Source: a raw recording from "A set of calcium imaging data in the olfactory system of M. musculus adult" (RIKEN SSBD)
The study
In vivo two-photon GCaMP imaging of the adult mouse olfactory system (sensory neurons, their axon terminals in glomeruli, mitral/tufted cells), comparing activity during nasal airflow and during odors at several dilutions.

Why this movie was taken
It is one recording of many in the collection, a full-field odor trial in a living, tracheotomized mouse. GCaMP3 (brighter when calcium rises) is in mitral/tufted cells; that these are dendrites in glomeruli is inferred. Odor: hexanoic acid, 1:100 (from the file name). Artificial sniffing, one cycle per 0.6 s (inferred). Stimulus times are not recorded; onset near 55 s is inferred from other trials of the series, and offset is unknown. Both panels show the same 509 x 509 µm field, 1.99 µm per pixel. Left: fluorescence, gray. Right: dF/F against the mean of 48-53 s (black no change; red, yellow, white increases; blue, cyan decreases), blurred 4 µm, detector offset not subtracted. 88 frames, 0.429 s apart, 3-frame running mean, 39.9 to 77.3 s of an 81 s recording. No motion or bleaching correction. Sniffs are not resolved; fast flicker or banding may be aliasing.

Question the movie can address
Does mitral/tufted fluorescence change around the inferred odor time, and if so where, when and in which direction?

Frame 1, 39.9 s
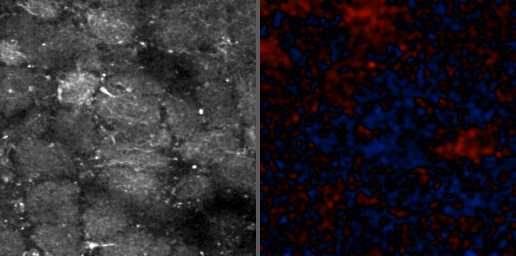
The mitral and tufted cells, the output neurons of the olfactory bulb, are in a pre-odor state with weak, uneven activity. Their GCaMP3 fills rounded, finely fibrous territories, mostly around 80-130 µm across and separated by darker gaps. These are probably glomeruli, where apical dendritic tufts branch; the few small, very bright bodies with a process may be tufted cell somata.

In the mouse bulb generally, each glomerulus collects axons of sensory neurons expressing one odorant receptor. Their glutamate depolarizes the tufts, calcium enters, and GCaMP3 brightens, while local interneurons restrain both the axon terminals and the tufts. Because the mouse breathes through a tracheal tube, artificial sniffing sets nasal airflow independently of breathing, and airflow alone can drive some sensory neurons. Hexanoic acid should add receptor-specific drive, so excitation in some glomeruli and suppression in others are both possible.

One glomerulus-sized patch of textured neuropil is modestly brighter than its own 48-53 s mean, as are broader areas around two bright tufts elsewhere; most of the field differs only weakly. Since that reference lies later, these tufts are more active now than they will be then, perhaps through spontaneous or airflow-driven input, although slow focus drift could contribute to the broader differences.

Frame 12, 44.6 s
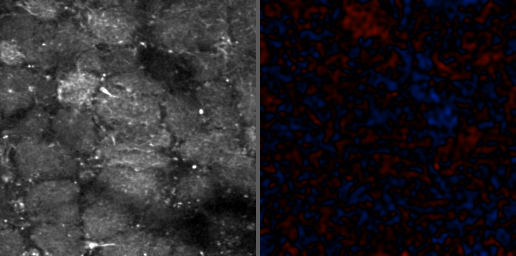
The mitral and tufted cells remain in their pre-odor state, and activity in their tufts waxes and wanes in separate patches without building into a sustained response. The textured patch noted earlier dims within a second, brightens again around 42.5 s and is only faintly above reference by 44.6 s. Another glomerulus-sized tuft area also fades and returns but is out of step, weak when the first recovers and clearer at the end. A neighbouring strip of neuropil stays slightly below its later mean.

Tufts within a glomerulus share sensory input and are coupled to one another, so such patchy fluctuations probably reflect glomerulus-specific spontaneous or airflow-driven drive. Sniff-locked calcium signals sampled this slowly could also alias into apparent waxing and waning. The quick reversals make slow focus drift a poorer explanation for these patches than I suggested, though brief tissue movement remains possible, especially for the single bright punctum that peaks near 42.5 s and fades.

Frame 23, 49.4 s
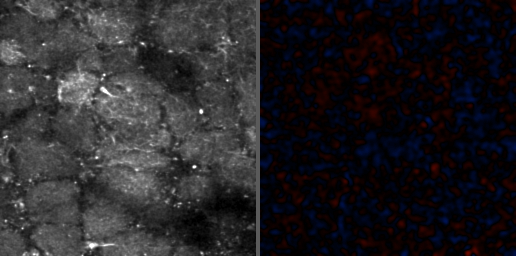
The mitral and tufted cells are still at pre-odor baseline, with small, local fluctuations and no coordinated response. The tuft area that was clearer at 44.6 s stays modestly active to about 46.3 s, weakens, partly returns at 47.6 s, dips slightly below reference at 48.5 s and is faintly above it again at 49.4 s. Tufts and fine processes in a separate region brighten slightly around 46.3-46.8 s, then settle.

The low strip is now mainly a roughly glomerulus-sized patch of neuropil, below reference through 46.8 s. The deficit spreads weakly into neighbouring tufts at 47.6 s, then fades. This could be a small rise in local input or a release from inhibition, but slight focus drift could do the same.

The overall quieting is not evidence that the circuit calmed, because frames from 48 s belong to the reference itself. It does show how small baseline fluctuations are, a yardstick for any odor response.

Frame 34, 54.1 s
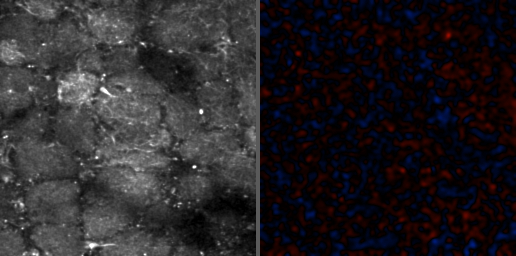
The mitral and tufted cells are still at baseline just before the inferred odor time, and no sustained or coordinated response has begun by 54.1 s. Small fluctuations continue within individual tuft territories. Neuropil beside an isolated, very bright body is modestly above reference at 50.2 s, below it by 52.4 s, and still slightly below at 54.1 s, while neighbouring tufts rise briefly around 53.2 s. A rounded tuft territory dips at 51.9 s and recovers by 52.4 s. The brightest textured tuft, beside the elongated soma-like body, dips at 53.2 s and recovers by 54.1 s.

Dips that fit single tuft territories suggest that the dendrites sharing a glomerulus lose drive together, through either weaker airflow or spontaneous input or brief local inhibition. Aliased sniff rhythm could produce the same thing; uniform focus drift would not so easily pick out single territories. Most of this interval helps define the reference, so its near-zero average is built in. The brief swings still set the level an odor response must exceed and outlast.

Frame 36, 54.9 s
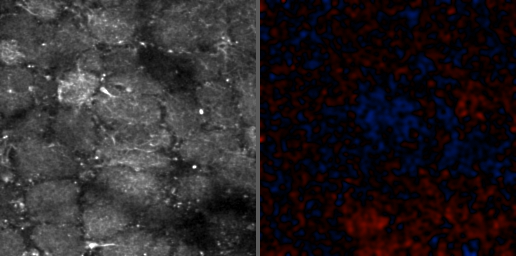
The mitral and tufted cells may be starting to respond to hexanoic acid, and the first credible change is a rise in tufts near the bright soma with a process. From 54.5 to 54.9 s a rounded tuft territory there goes from faintly to clearly above reference (about 2% to 6%), and a tuft beside it joins, amid a weaker, broader rise; before the odor neither strayed more than about 2%. These tufts probably receive more sensory glutamate. The 3-frame mean can spread a step back by one frame, so the input may only just be arriving.

The large fibrous tuft drops below reference at 54.5 s, and the drop deepens and widens by 54.9 s, with a weaker decrease in tufts on the far side of the isolated bright body. It reaches only about 5%, against earlier dips of about 3%, and two repeat trials of the same field show no dip before the rise. It is therefore more likely a baseline fluctuation than odor-driven inhibition. The timing of the rise fits the inferred onset near 55 s.

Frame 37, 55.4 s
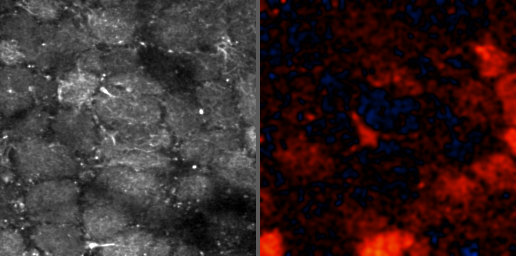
The mitral and tufted cells now respond together across several glomeruli, very probably to hexanoic acid. Within one frame step, several tuft territories rise well above every baseline fluctuation: one beside the bright soma with a process, one at the nearby corner, and a group along the far flank that includes the fibrous cluster. The rounded tuft that was rising at 54.9 s lies next to the strong riser by the bright soma and is itself only modestly raised.

A branched, soma-like body with a process, barely visible before, also brightens against its weakly responding surroundings. It is probably a tufted cell whose spiking admits calcium, perhaps driven by a tuft elsewhere, though a focus shift could also reveal it.

The large fibrous tuft beside the elongated soma stays partly below reference while its neighbours rise, which fits receptor-specific excitation with local inhibition or lost airflow drive. The sharp territorial limits make a tilting focal plane less likely, but persistence is still untested.

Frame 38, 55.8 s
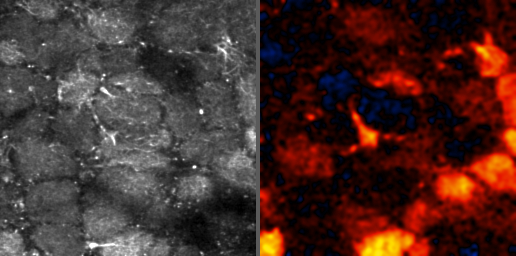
The mitral and tufted cells' response to hexanoic acid strengthens in the territories that rose at 55.4 s. Two neighbouring glomerular tufts on the far flank have gone from a diffuse rise to separate, strongly active units with a quiet gap between them. This suggests that each sums its own receptor-specific sensory input, with little spillover. The 3-frame mean and GCaMP3's slow rise mean that calcium probably climbed faster than it appears to.

The branched soma-like body brightens further, and its processes now stand out, as does a thin process leading from the fibrous cluster. Calcium rising throughout the branched cell would fit spikes invading its dendrites, although a focus shift remains possible for this cell. A narrow band of tuft bordering the large fibrous one also joins.

That large tuft stays partly below reference, and the bright textured tuft across the elongated soma now falls too. Decreases beside growing excitation fit lateral inhibition, but lost airflow drive is not excluded.

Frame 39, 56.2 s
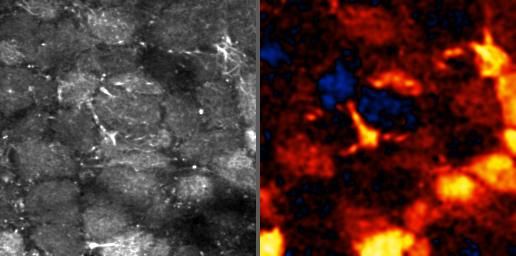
The mitral and tufted cells' odor response keeps building in the same glomeruli rather than spreading to new ones. Calcium climbs steeply almost everywhere it had begun to rise, including the tuft by the bright soma and the corner tuft, which are already near their ceiling. The fibrous cluster and the long tuft next to it on the far flank run about 0.2 s behind and are now catching up. Such a small stagger could reflect receptors that differ in sensitivity to hexanoic acid, so that some glomeruli need longer to accumulate sensory drive. The rise has now continued for more than one inferred sniff cycle, which argues against a single aliased transient.

Within the cluster, coarse dendrites and the broken, thin process beside it brighten together, which fits depolarization shared along connected dendrites. The branched soma-like body climbs as fast as the excited tufts.

The textured tuft across the elongated soma is now below reference over nearly its whole territory, as is a smaller tuft cut off by the edge of the field, while the large fibrous one stays only partly so. Glomerulus-wide deepening fits inhibition of the tuft or its sensory terminals, though lost airflow drive would look the same.

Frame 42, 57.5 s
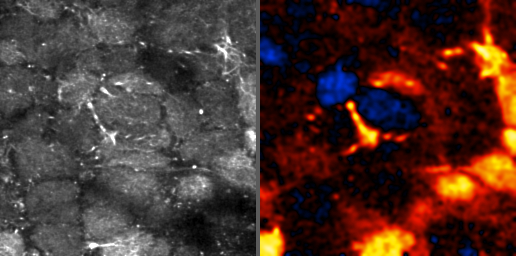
The mitral and tufted cells' response to hexanoic acid is now sharpening. Most far-flank tufts hold a near-plateau, while the tuft by the bright soma, an early peak, has already lost about a fifth of its rise, and weakly excited tufts fall back. Suppression meanwhile fills three glomeruli. The large fibrous tuft, partly below reference at 56.2 s, is so over most of its area by 57.1 s, and the textured tuft and the small one at the field edge deepen. The decreases stop at territory edges, directly beside the still-active bordering band, which argues further against focus drift.

Suppression lagging excitation would fit recruited periglomerular and short-axon cells, but GCaMP3's slow decay after lost airflow drive could produce the same delay. In other mice, suppressed mitral/tufted calcium nearly always came with reduced glutamate input [PMC8059884], which favours a loss of sensory drive over inhibition of the tufts alone.

The branched soma-like body stays active. Calcium is now also high at the far tip of its long process, in the gap between the textured and large fibrous tufts, but that tip rose about 0.9 s after the body. It may be a slower compartment or a second small structure. A thin process leading to the far-flank tufts also becomes clearer.

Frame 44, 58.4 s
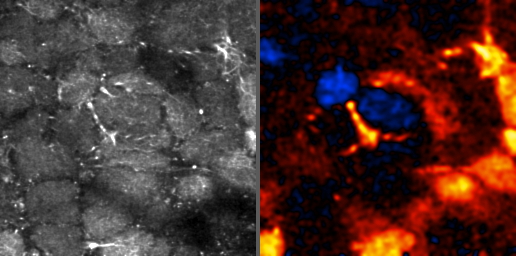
The mitral and tufted cells' odor response is now changing in composition: one glomerulus joins late while several early responders ease. A tuft territory on the far-flank side of the suppressed large fibrous tuft first leaves its baseline range at about 57.1-57.5 s, brightens along their shared border, and then fills more widely by 58.4 s. It trails the other excited tufts by about 2.5 s.

That lag could reflect sensory neurons with low sensitivity to hexanoic acid, slowly building input or waning inhibition. In other mice, hexanoic acid can evoke slowly facilitating glutamate release in some glomeruli [PMC8059884]. The same tuft joins with the same lag in two repeat trials, so a spontaneous fluctuation is unlikely.

Meanwhile the corner tuft and the tuft by the bright soma lose about a fifth of their signal, and the bordering band and two strong far-flank tufts dim too, probably through sensory adaptation or growing inhibition. The branched soma-like body eases while the tip of its process holds, and neuropil beside it slips slightly below reference. Suppressed tufts stay down. Opposite changes in adjoining territories do not fit simple odor offset or uniform focus drift.

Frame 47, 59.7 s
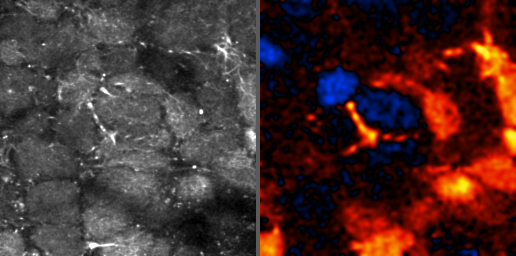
The late-joining glomerulus has now become a full member of the odor response. Calcium, first raised mainly along the border with the suppressed large fibrous tuft, fills most of the late tuft's territory by 59.2 s and holds at 59.7 s. It ends at a sharp outer edge, leaving one small, weakly responding spot inside, perhaps a vessel, an unlabelled cell body or a dendrite-poor pocket.

This persistence makes a spontaneous fluctuation less likely still. It suggests that the tuft's dendrites now share a common drive, either from slowly accumulating sensory input or from lifting inhibition.

The bordering band keeps dimming as this neighbour strengthens, so the two probably belong to separately driven glomeruli. Early responders also ease, most steeply the corner tuft, which loses more than a quarter of its rise in 1.3 s, while the strongest far-flank tuft holds. Such unequal decline would fit adaptation or inhibition that differs between glomeruli. Weakly raised neuropil settles further. The suppressed tufts stay down and the branched soma-like body stays active with its processes, so the odor-evoked pattern is being reshaped rather than ending.

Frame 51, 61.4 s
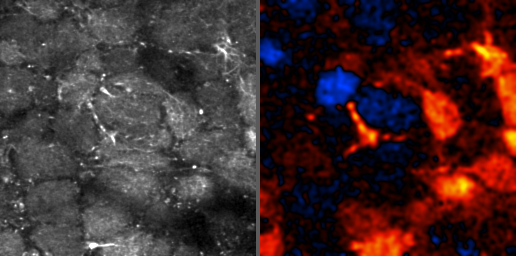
The mitral and tufted cells' odor response is losing strength in early responders while the late-joining glomerulus holds its drive. Calcium falls gradually in the band bordering the large fibrous tuft, which is now only weakly raised, and in the corner tuft. It falls less in the far-flank tufts and in the strong tufts beside them. The late tuft stays fully active, perhaps slightly stronger, so the decline is not uniform across the field.

Glomerulus-specific adaptation of sensory neurons, or inhibition that grows unevenly, could produce this split. In other mice most tufted cells peak within 3 s and then adapt during a 15 s odor, while mitral cells vary more [PMC4219419]. Odor offset combined with different decay rates is possible, but the late tuft's persistence and the continued suppression make a simple shutdown less likely.

The textured tuft and the large fibrous one both stay suppressed at unchanged depth, so whatever holds them down has not let go. The branched soma-like body and its processes ease modestly too, which would fit fewer spikes as its own, unidentified glomerular input weakens.

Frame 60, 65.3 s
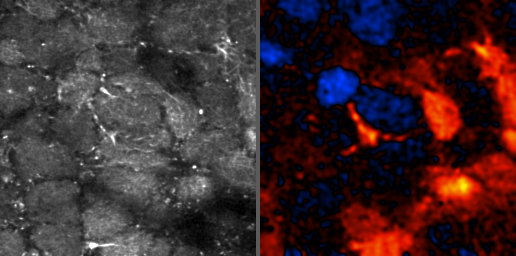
The mitral and tufted cells' odor response continues, with excitation easing in some glomeruli while suppression extends to another. Calcium slips slowly in the far-flank tufts, their fibrous cluster and the corner tuft, whereas the late-joining tuft and the strongest tuft near the far flank barely change. The branched soma-like body eases slightly and the tip of its process more clearly.

A tuft territory beyond the textured one, on the side away from the branched body, was only patchily below reference at 61.4 s. It is more continuously so by about 62.5 s and nearly throughout by 65.3 s, and part of a neighbouring territory deepens too. This tuft had been weakly excited at first, peaking near 56.6 s, so the same glomerulus goes from excitation to suppression within one odor period, as it also does in two repeat trials. Slowly recruited inhibition or sensory terminals that become less responsive could cause this. Bleaching or focus drift may contribute, but the steady late tuft argues against a uniform loss.

The textured, large fibrous and field-edge tufts stay suppressed. Sustained excitation and suppression give no clear sign of odor offset.

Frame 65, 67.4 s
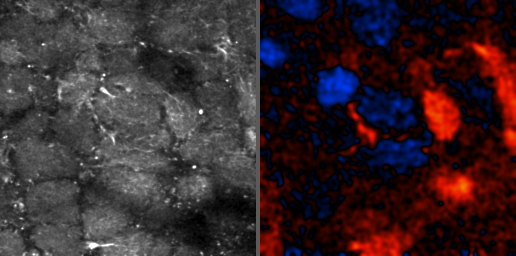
The mitral and tufted cells may be starting to lose their hexanoic acid drive, because several excited glomeruli weaken together after a long, slow decline. Up to 67.0 s the strongest tuft eases only modestly. By 67.4 s it, the broad, weaker tuft beside it and the tuft by the bright soma all drop more steeply, and the branched soma-like body and its process dim at the same step. This synchrony fits odor offset better than glomerulus-by-glomerulus adaptation, though a focus shift or brief fluctuation remains possible until the fall continues.

The late-joining tuft stays strongly active and the far-flank tufts ease only slightly. The corner tuft, which had already declined to a weak rise, does not drop with the others. Some inputs may outlast the rest, or local circuits may sustain them.

Neuropil across the branched cell's process from the large fibrous tuft, only slightly below reference earlier, becomes a coherent suppressed patch by 67.4 s. It follows a different time course from the large fibrous tuft, so it is probably a separate glomerulus. Fading excitation may be unmasking inhibition there. The textured tuft stays suppressed, so baseline has not returned.

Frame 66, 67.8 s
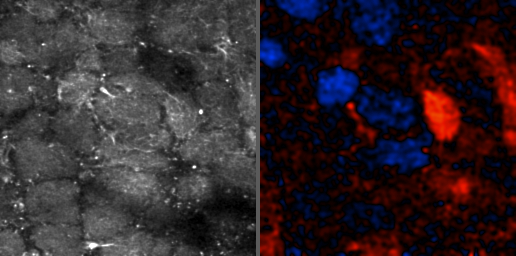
The mitral and tufted cells are now losing their excitatory odor drive across most responding glomeruli, which makes hexanoic acid offset the likeliest cause. Within one frame step, calcium collapses in the tuft beside the bright soma with a process, shrinks to a small core in the strong tuft toward the far flank, and drops in the far-flank tufts that had only eased before. A fall this fast after seconds of slow decline fits lost sensory glutamate and calcium clearance better than gradual adaptation.

The branched soma-like body and most of its process dim sharply too, as expected if spiking stops with the input. The far tip of the process does the opposite and begins to brighten, so it must be controlled separately, as another compartment or another small structure beside it.

The late-joining tuft barely changes, and suppressed tufts stay down, so uniform focus drift is unlikely. Because that tuft also started late, slow sensory input or slow local-circuit dynamics are likelier than receptors sensitive to traces of remaining odor. A weakly raised tuft near the bright soma slips patchily below reference, perhaps from lingering inhibition.

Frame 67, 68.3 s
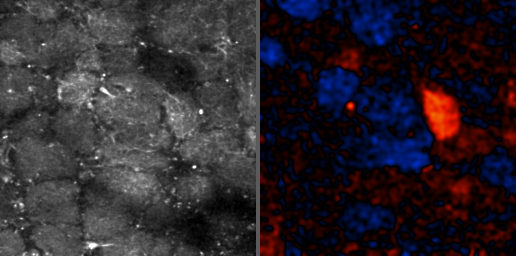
The mitral and tufted cells have now lost most of their hexanoic acid excitation, and some tufts swing below reference rather than simply returning to it. Calcium in the far-flank tufts falls within one step to a few small remnants, following the tufts that collapsed by 67.8 s. Because the 3-frame mean smears this fall, their drive probably ended nearly together.

The branched soma-like body and most of its process drop to or just below reference, while the small bright spot at the tip of the process, about 70 µm away between the textured and large fibrous tufts, stays raised and keeps brightening. Slow clearance would not make it brighten, so the tip probably receives its own drive at odor offset.

The weakly raised tuft near the bright soma, patchily low at 67.8 s, is now coherently below reference. So is the broad tuft beside the strongest far-flank one, which had been strongly excited itself. Inhibition outlasting excitation, an after-hyperpolarization, or sensory terminals left less responsive to airflow could produce this undershoot.

The late-joining tuft holds, perhaps slightly stronger, so its input or local circuit outlasts the others'. The textured tuft becomes slightly less suppressed, possibly early recovery.

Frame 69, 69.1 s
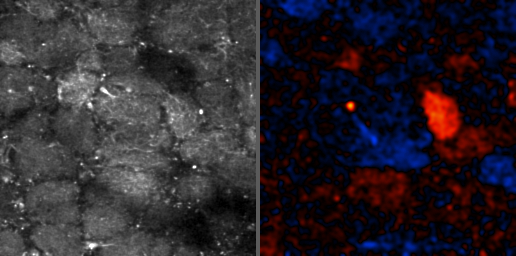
The mitral and tufted cells are now recovering from odor-period suppression, but each glomerulus does so at its own rate. The textured tuft, still clearly below reference at 68.3 s, rises to near it within two steps, by 69.1 s. The large fibrous tuft recovers only partly, the territory next to it across the branched cell's process stays clearly low, and the broad far-flank tuft that had been excited sinks further. Fading interneuron inhibition or returning airflow-driven input could explain the recovery.

The undershoot in the rounded tuft near the bright soma fades almost completely, so any lingering inhibition there is brief, but the strongly excited tuft beside it now slips below reference. Beyond the low territory, another tuft becomes coherently but weakly raised, possibly rebound activity.

The branched cell and the tip of its process diverge further: the soma-like body and the process fall well below reference while the spot at the tip brightens strongly. Reduced tonic input could lower the cell, and the tip may be a dendritic compartment or a neighbouring small cell excited at offset. The same split occurs in two repeat trials, so a focus shift is unlikely. The late-joining tuft remains strongly active.

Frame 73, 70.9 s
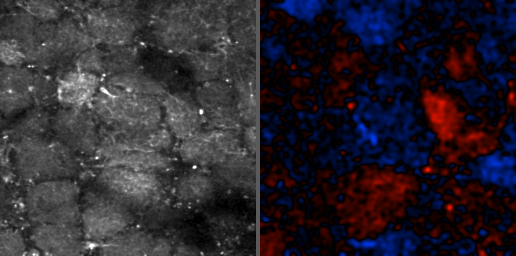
The last strong odor-period activity is now fading, while a weaker after-response spreads elsewhere among the mitral and tufted cells. The late-joining tuft stays near full strength until about 70.0 s, then drops clearly by 70.9 s, roughly 2-3 s after most responders collapsed. Its delayed start and end fit slow sensory input or slow local-circuit dynamics. The spot at the tip of the branched cell's process peaks near 69.6 s and then loses most of its signal by 70.9 s, so its offset activity is a brief burst. The branched body and process stay below reference.

Beyond the low territory next to the large fibrous tuft, the weak rise extends by 70.0 s into adjoining neuropil and persists, apparently crossing a territory boundary. Rebound after inhibition or returning airflow-driven input could explain it.

The large fibrous tuft and the low territory beside it both remain below reference, so recovery there is incomplete. The broad far-flank tuft and the tuft by the bright soma, both strongly excited earlier, sit in a persistent undershoot, and the tuft beyond the textured one deepens again. The textured tuft reaches and slightly passes reference.

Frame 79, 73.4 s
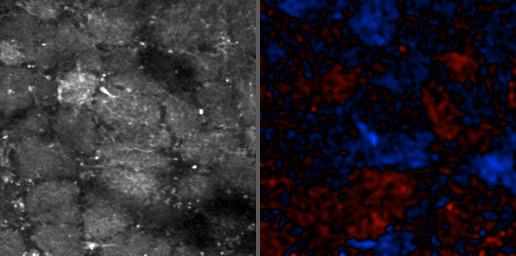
The mitral and tufted cells' last strong odor-evoked activity is winding down, while weaker changes persist in several glomeruli. The late-joining tuft pauses around 71.3 s, then falls unevenly until only a faint, broken rise remains at 73.4 s; its neighbouring extension fades too. Its fall from four fifths to one fifth takes about 3 s, against 1.3 s or less in the early responders, and GCaMP signals generally decay at 1-5 per second [PMC4630588]. Its sensory or local-circuit drive therefore probably tapers off rather than stopping abruptly.

Most of the large fibrous tuft returns close to reference from about 72.1 s, while the territory next to it, across the branched cell's process, stays low. The sharp boundary with the weakly raised tuft beyond suggests separate input compartments, with lingering inhibition or reduced airflow drive in the low one.

The textured tuft now stays about 5% above reference, just beyond its pre-odor swings, which would fit rebound as suppression lifts. The weakly raised tuft eases only modestly, whereas the branched body and process and the broad far-flank tuft stay suppressed, so baseline has not returned.

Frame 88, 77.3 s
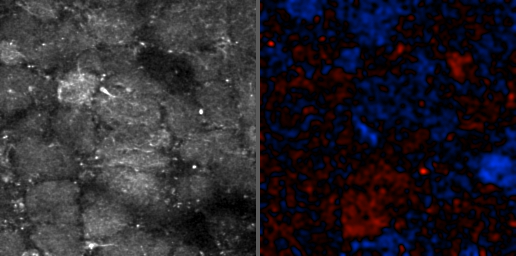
The mitral and tufted cells have now lost their last strong odor-evoked excitation, and what remains is a weak, patchy after-state. The late-joining tuft's broken rise fades by about 75.2 s and its territory is at or slightly below reference by 76.0 s, completing its slow shutdown.

The textured tuft, suppressed during odor, reaches about 8% above reference near 75.2 s and eases toward 4% by 77.3 s. That is twice its largest pre-odor swing and recurs in two repeat trials, so it is probably rebound as suppression lifts. The low territory beside the large fibrous tuft recovers mainly after 76.0 s while a shallow deficit returns over the fibrous tuft itself.

Beyond them, the weak rise persists and becomes more confined to one sharply bounded territory, suggesting a glomerulus-specific input. The branched body and its process, and the broad far-flank tuft that was strongly excited, remain low 9 s after most excitation collapsed. Lingering inhibition or sensory terminals left less responsive to airflow could explain this. Bleaching or a focus shift is harder to argue, because the whole field is only about 1% low, the tissue has not visibly shifted, and the same compartments undershoot in the repeats.

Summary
Mitral and tufted cells receive odor input in glomeruli, where sensory glutamate raises dendritic calcium and local interneurons restrain the circuit. From 39.9 to about 54 s, tufts showed only small, local fluctuations. A faint rise appeared at 54.9 s, then several glomeruli and a branched, soma-like body became excited together at 55.4 s. Excitation strengthened to about 57 s while three tufts fell below baseline, the large fibrous one filling in last. Another glomerulus joined about 2.5 s after the rest as several early responders eased, and a tuft that had first been weakly excited was suppressed by 65.3 s. Most excitation collapsed between 67.4 and 68.3 s, probably at odor offset about 12 s after onset. Some strongly excited tufts and the branched body then undershot baseline, the textured tuft recovered by about 69 s and rebounded weakly, and the late tuft faded only between 70 and 76 s. Weak increases and deficits remained at 77.3 s. Glomerulus-specific sensory input, adaptation and inhibition probably shaped these differences, but the movie cannot separate them.

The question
The movie answers where, when and in which direction clearly, but hexanoic acid as the cause only partly. Fluorescence rises in several glomerulus-sized territories and the branched cell from 55.4 s, close to the inferred onset, and falls in others. Compare 39.9 and 55.4 s for onset, 59.7 s for the mixed pattern, 67.8 s for the collapse and 77.3 s for the after-state. Sharp territorial limits, opposite neighbouring changes and stable tissue position argue against uniform drift. Two repeat trials of the same field show the same excited, suppressed and late territories, so the pattern is tied to the stimulus rather than spontaneous. However, stimulus times are unrecorded and no airflow-only or other-odor control was compared. The running mean blurs timing by about a frame, and unsubtracted detector offset makes dF/F amplitudes unreliable.

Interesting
1. The late tuft reaches half its rise about 2.5 s after most others and loses half about 4 s after them. The same tuft is late in both repeats. Slow, facilitating sensory input, seen with hexanoic acid in other mice [PMC8059884], or local-circuit dynamics could explain this. I am confident of the timing, not the cause. Imaging sensory terminals or glutamate alongside, at several dilutions, would test it.

2. Three tufts are suppressed from the start but recover differently: the textured one quickly and with a weak rebound, the large fibrous one and the one at the field edge more slowly. The suppression is convincing; its mechanism is unknown. In other mice such suppression nearly always accompanies reduced glutamate input [PMC8059884]. Turning airflow off, or blocking GABA receptors locally, would help separate the causes.

3. The branched cell is excited beside suppressed tufts, and its body and process fall below baseline at offset, just as a spot at the tip of the process, about 70 µm away, brightens for about 3 s. The split recurs in both repeats, which makes a focus shift unlikely. The spot may be a separately driven dendritic compartment or a neighbouring small cell. Volumetric imaging with tracing would tell.

